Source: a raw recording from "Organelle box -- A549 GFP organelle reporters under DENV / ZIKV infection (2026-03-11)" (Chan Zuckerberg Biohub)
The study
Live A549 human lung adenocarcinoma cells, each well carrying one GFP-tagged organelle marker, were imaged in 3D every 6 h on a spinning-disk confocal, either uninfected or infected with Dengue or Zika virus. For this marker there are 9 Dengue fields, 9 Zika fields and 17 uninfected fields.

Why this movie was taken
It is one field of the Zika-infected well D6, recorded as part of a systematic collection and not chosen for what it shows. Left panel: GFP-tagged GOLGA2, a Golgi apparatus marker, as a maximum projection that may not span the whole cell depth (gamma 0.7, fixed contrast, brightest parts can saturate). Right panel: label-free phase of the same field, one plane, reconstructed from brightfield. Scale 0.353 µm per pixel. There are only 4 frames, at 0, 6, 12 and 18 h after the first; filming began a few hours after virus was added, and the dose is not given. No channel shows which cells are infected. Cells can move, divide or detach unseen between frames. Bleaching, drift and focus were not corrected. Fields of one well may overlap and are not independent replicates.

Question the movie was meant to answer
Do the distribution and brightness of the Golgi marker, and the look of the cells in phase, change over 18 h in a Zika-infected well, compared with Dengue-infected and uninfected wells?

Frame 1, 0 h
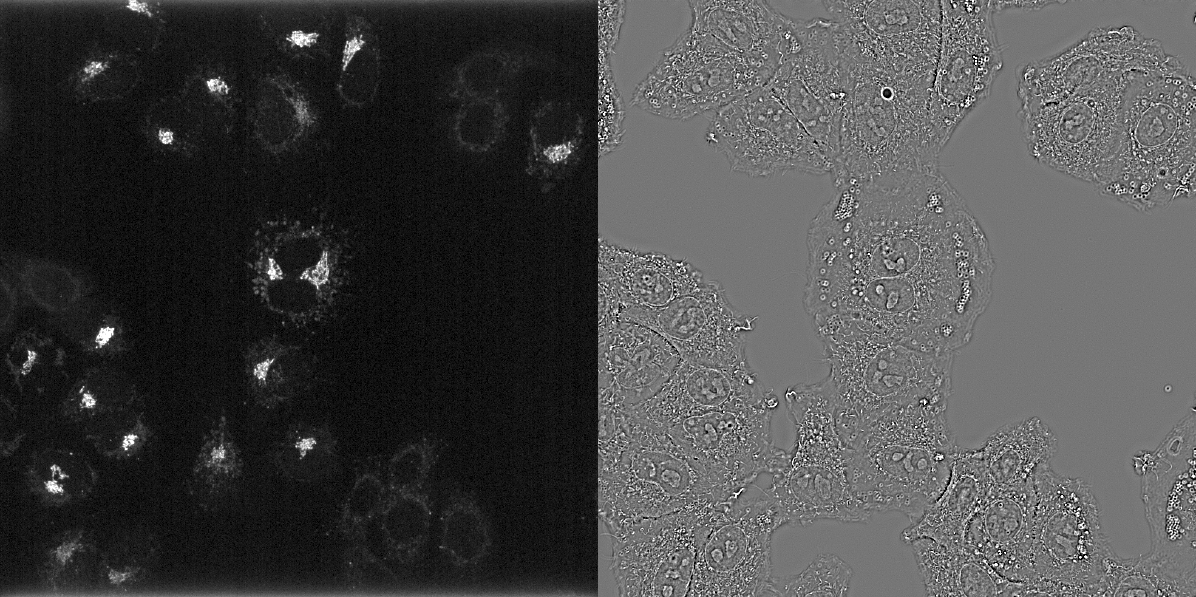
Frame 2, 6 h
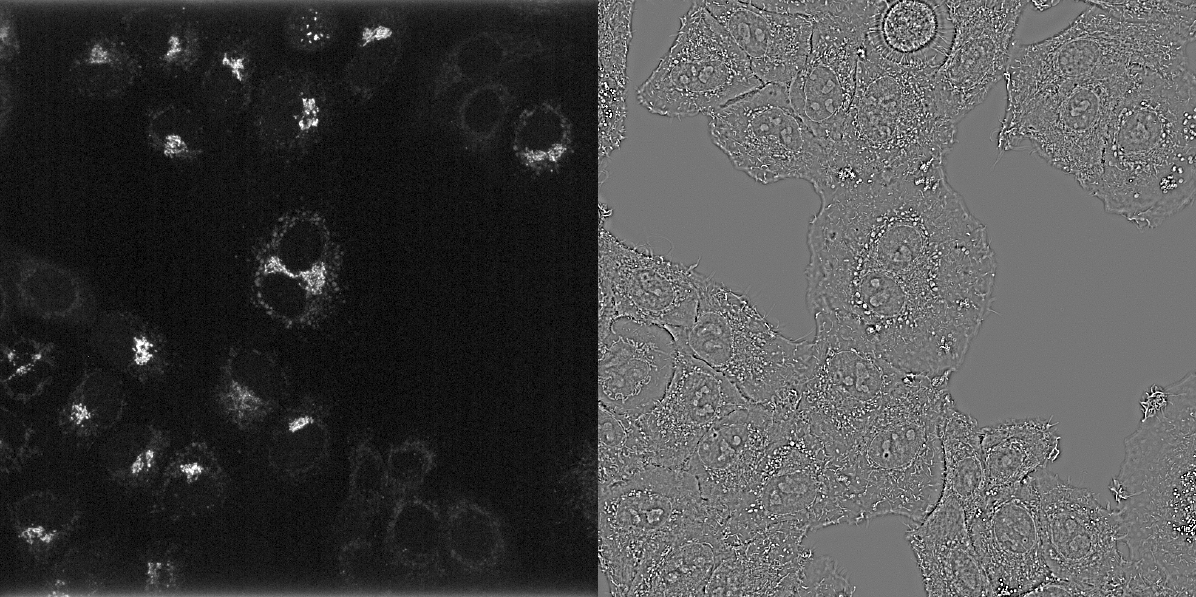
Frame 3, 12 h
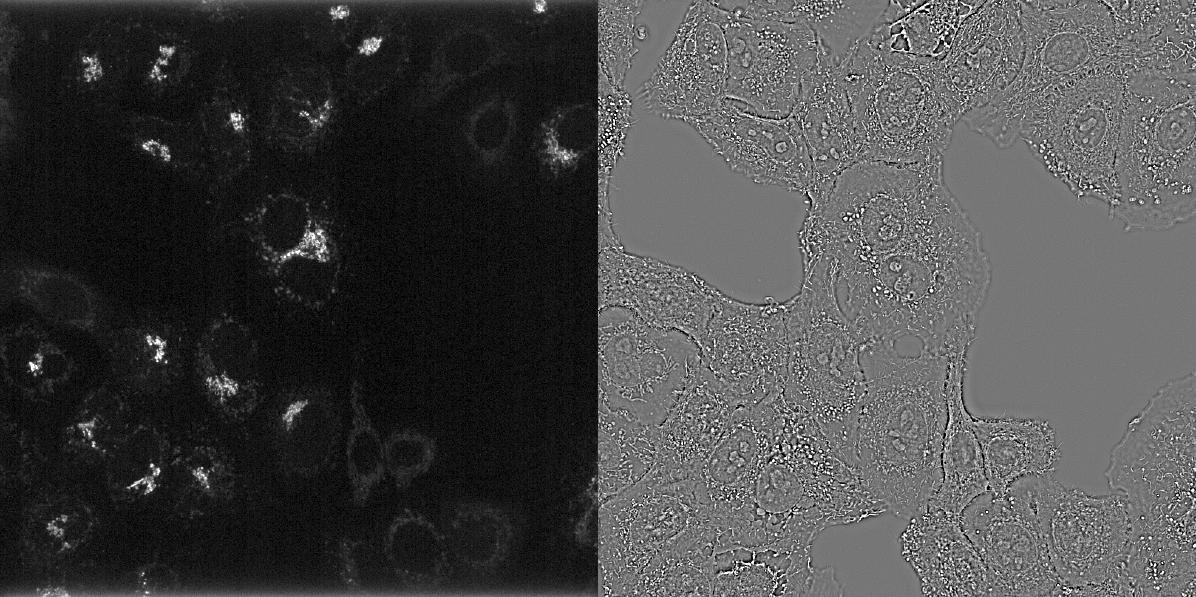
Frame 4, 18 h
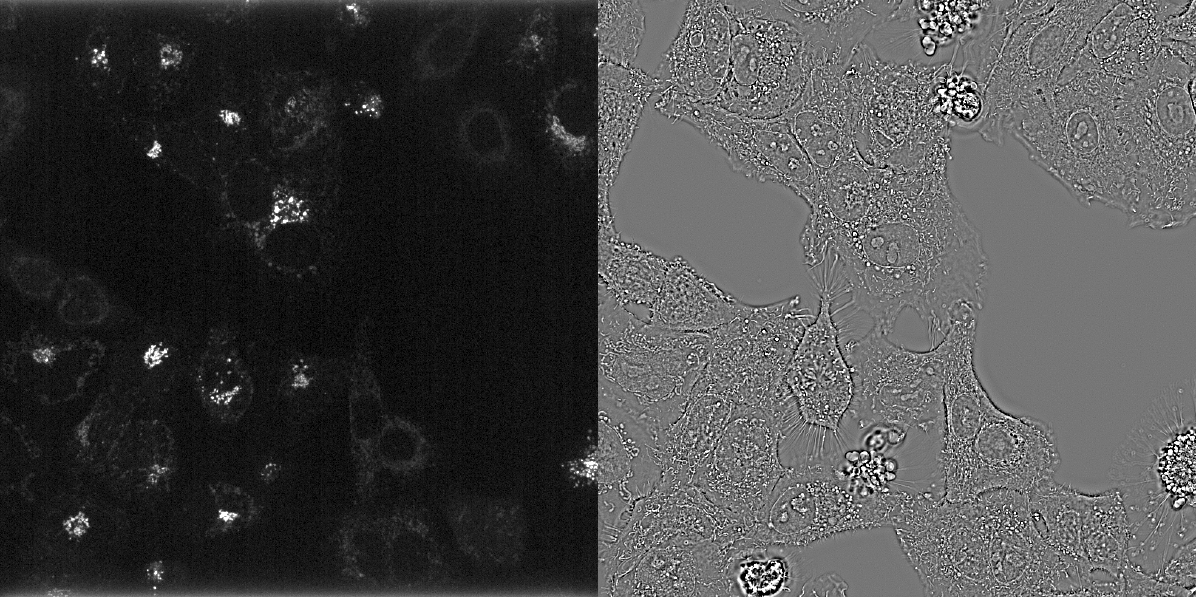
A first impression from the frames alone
Two separate Golgi masses join into one, then the single mass turns into coarse separate spots without leaving its place. Seen: two masses at 0 h are bridged at 6 h and become one mass with an arm at 12 h; at 18 h the mass is a cluster of rounded bright spots still between the nuclei, in a cell that is still spread. Established: dynein and centrosomes position the ribbon, while GM130 and GRASP proteins link its stacks. Inference: centripetal gathering apparently still works when lateral linking fails, so positioning and linking come apart in one cell. Swollen cisternae or early caspase cutting could give the same look.

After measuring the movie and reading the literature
Two Golgi clumps merge, then turn into beads
In one two-nucleus cell from a Zika-infected well, two Golgi masses joined between the nuclei, and by 18 hours the joined mass looked like a cluster of bright beads still in that place, though whether the beads are truly separate, or caused by the virus, was not tested.

The tests that would settle the meaning of this finding cannot be run on these files: bleaching recovery, a z-stack, a centrosome label and a label for infected cells. What follows is one cell seen four times. 

A spread cell with two nuclei has two Golgi masses at 0 h, a bridge at 6 h, one mass with an arm at 12 h and a tight group of bright beads at 18 h. Total signal falls only about 7% by 12 h, so one mass did not simply fade. The spread shrinks from 8.6 to 5.1 µm. Dips between neighbouring bright points stay at 64-72% of peak height, then fall to 37%. This survives changes of smoothing and added noise, and clipping would work the other way. The cell moves about 15 µm between 12 and 18 h; the Golgi stays only relative to the nuclei. 

Some measurements go against separate beads. The number of maxima scarcely changes (25 to 20), and with heavier smoothing and a low threshold 96% of the area is one object. A flatter Golgi in a maximum projection could also show deeper gaps. Unlinked stacks are my leading reading at only about 40%. 

Joining is probably ordinary gathering. An apparently binucleate uninfected cell holds one compact mass, but no uninfected merge was watched. 

Beading looks commoner in infected wells, as a lead. At 18 h it marks 23/55 Golgi in four infected-well movies, 22/54 without this cell, against 5/45 in two uninfected movies; at 0 h it is 1/53 against 3/34. Matching size and brightness leaves 17/40 against 4/34. Against this: the cutoff was chosen afterwards, there is one well per virus, ZIKV_7 alone shows 1/8 when matched, and the difference nearly vanishes at one strict setting, 3/47 against 0/29. Uninfected Golgi can also score as beaded. None of this says that the central cell was infected. 

The first reader's inference that positioning and linking come apart is therefore untested here. As a principle it is known: VAMP4 knockdown leaves GM130-positive fragments beside the nucleus, with microtubules intact and recovery lost. Dengue and Zika are reported to alter GM130 staining, as a diffuse pattern, and unlinking before mitosis is established. The record has no paper. What remains new is the order of events in one live cell, for which a limited search found no match.

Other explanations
Alternatives to unlinked stacks for the 18 h beads, roughly adding to 100% with it. 
Swollen but connected cisternae or patchy marker, 25%: unchanged number of maxima, one component at low threshold, and reported flavivirus Golgi expansion; no resolved cisternae. 
Early death or caspase cutting, 15%: rounded or dying cells in the field, but this cell is spread and its beads are gathered. 
Pre-mitotic (G2) unlinking, 10%: established process; against, no rounding seen by 18 h, the last frame, so it cannot be excluded. 
Projection, focus or shape change, 10%: a thinner or flatter Golgi, or a changed z window, overlaps less in a maximum projection and could deepen gaps. Simple blur, noise and clipping are poor explanations, but no z-stack is available. The same limit applies to the apparent 0-6 h bridge. 
For the merge only: two overlapping cells, about 5%; phase shows a shared outline at 0-12 h.

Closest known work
Nearest: PMC3695666 (opened, passages): VAMP4 knockdown in HeLa breaks the GM130-labelled ribbon into fragments that stay juxtanuclear, with normal stacking, intact microtubules and lost FRAP recovery. Same: broken-up look, position kept. Differs: knockdown, fixed GM130 images, no virus or prior merging, and linkage was actually tested. 
PMC8648732 (opened, passages): Dengue and Zika change GM130 staining in BHK-21, Vero and mosquito cells, like monensin. Differs: called expansion, diffuse, not followed in one cell, not A549. 
PMC8699624 (opened, passages): GM130-labelled Golgi at the core of and around the Zika viroplasm. Differs: fixed SNB19 cells; no merge or beading in the passages read. 
PMC10941482 (opened, passages): G2 unlinking into isolated stacks, and binucleation. Differs: no Golgi merging in binucleate cells in the passages read. 
PMC4726779 (opened, passages): GRASP loss or phosphorylation unlinks the ribbon. 
Abstracts only: PMC10864233, PMC7290758, PMC6972958. 
Left as new: only the order of events, merging then gathered beading, in 1 live binucleate cell in a Zika well. Searches for Golgi merging in binucleate cells found no match, a limited search.

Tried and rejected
Fragmentation score (5 or more components, largest under 30%): too strict, 3 objects in 3 of 4 infected-well movies at 18 h, 0 in uninfected. 
Valley/peak ratio: also flags small, rounded, dividing or cropped objects; cutoff not preset. At smoothing 0.5 and cutoff 0.5 it checks uninfected and 39/55 infected Golgi beaded at 18 h; at smoothing 1.0 and cutoff 0.5, 0/29 and 11/47. Direction was infected above uninfected at 18 h for all nine settings, size of the difference not stable. 
Large Golgi only (area 700 px or more): too few at 18 h (infected 2/3 below 0.5, uninfected 0/3), and 2 earlier large uninfected objects also fall below 0.5 (0.47, 0.48), so a low ratio is not infection-specific. 
Large uninfected cells with many scattered spots (uninfected1_6) show that spots alone are not infection-specific. 
Dropped from the first version: any statement that infection-related link loss is the more likely cause in this cell.

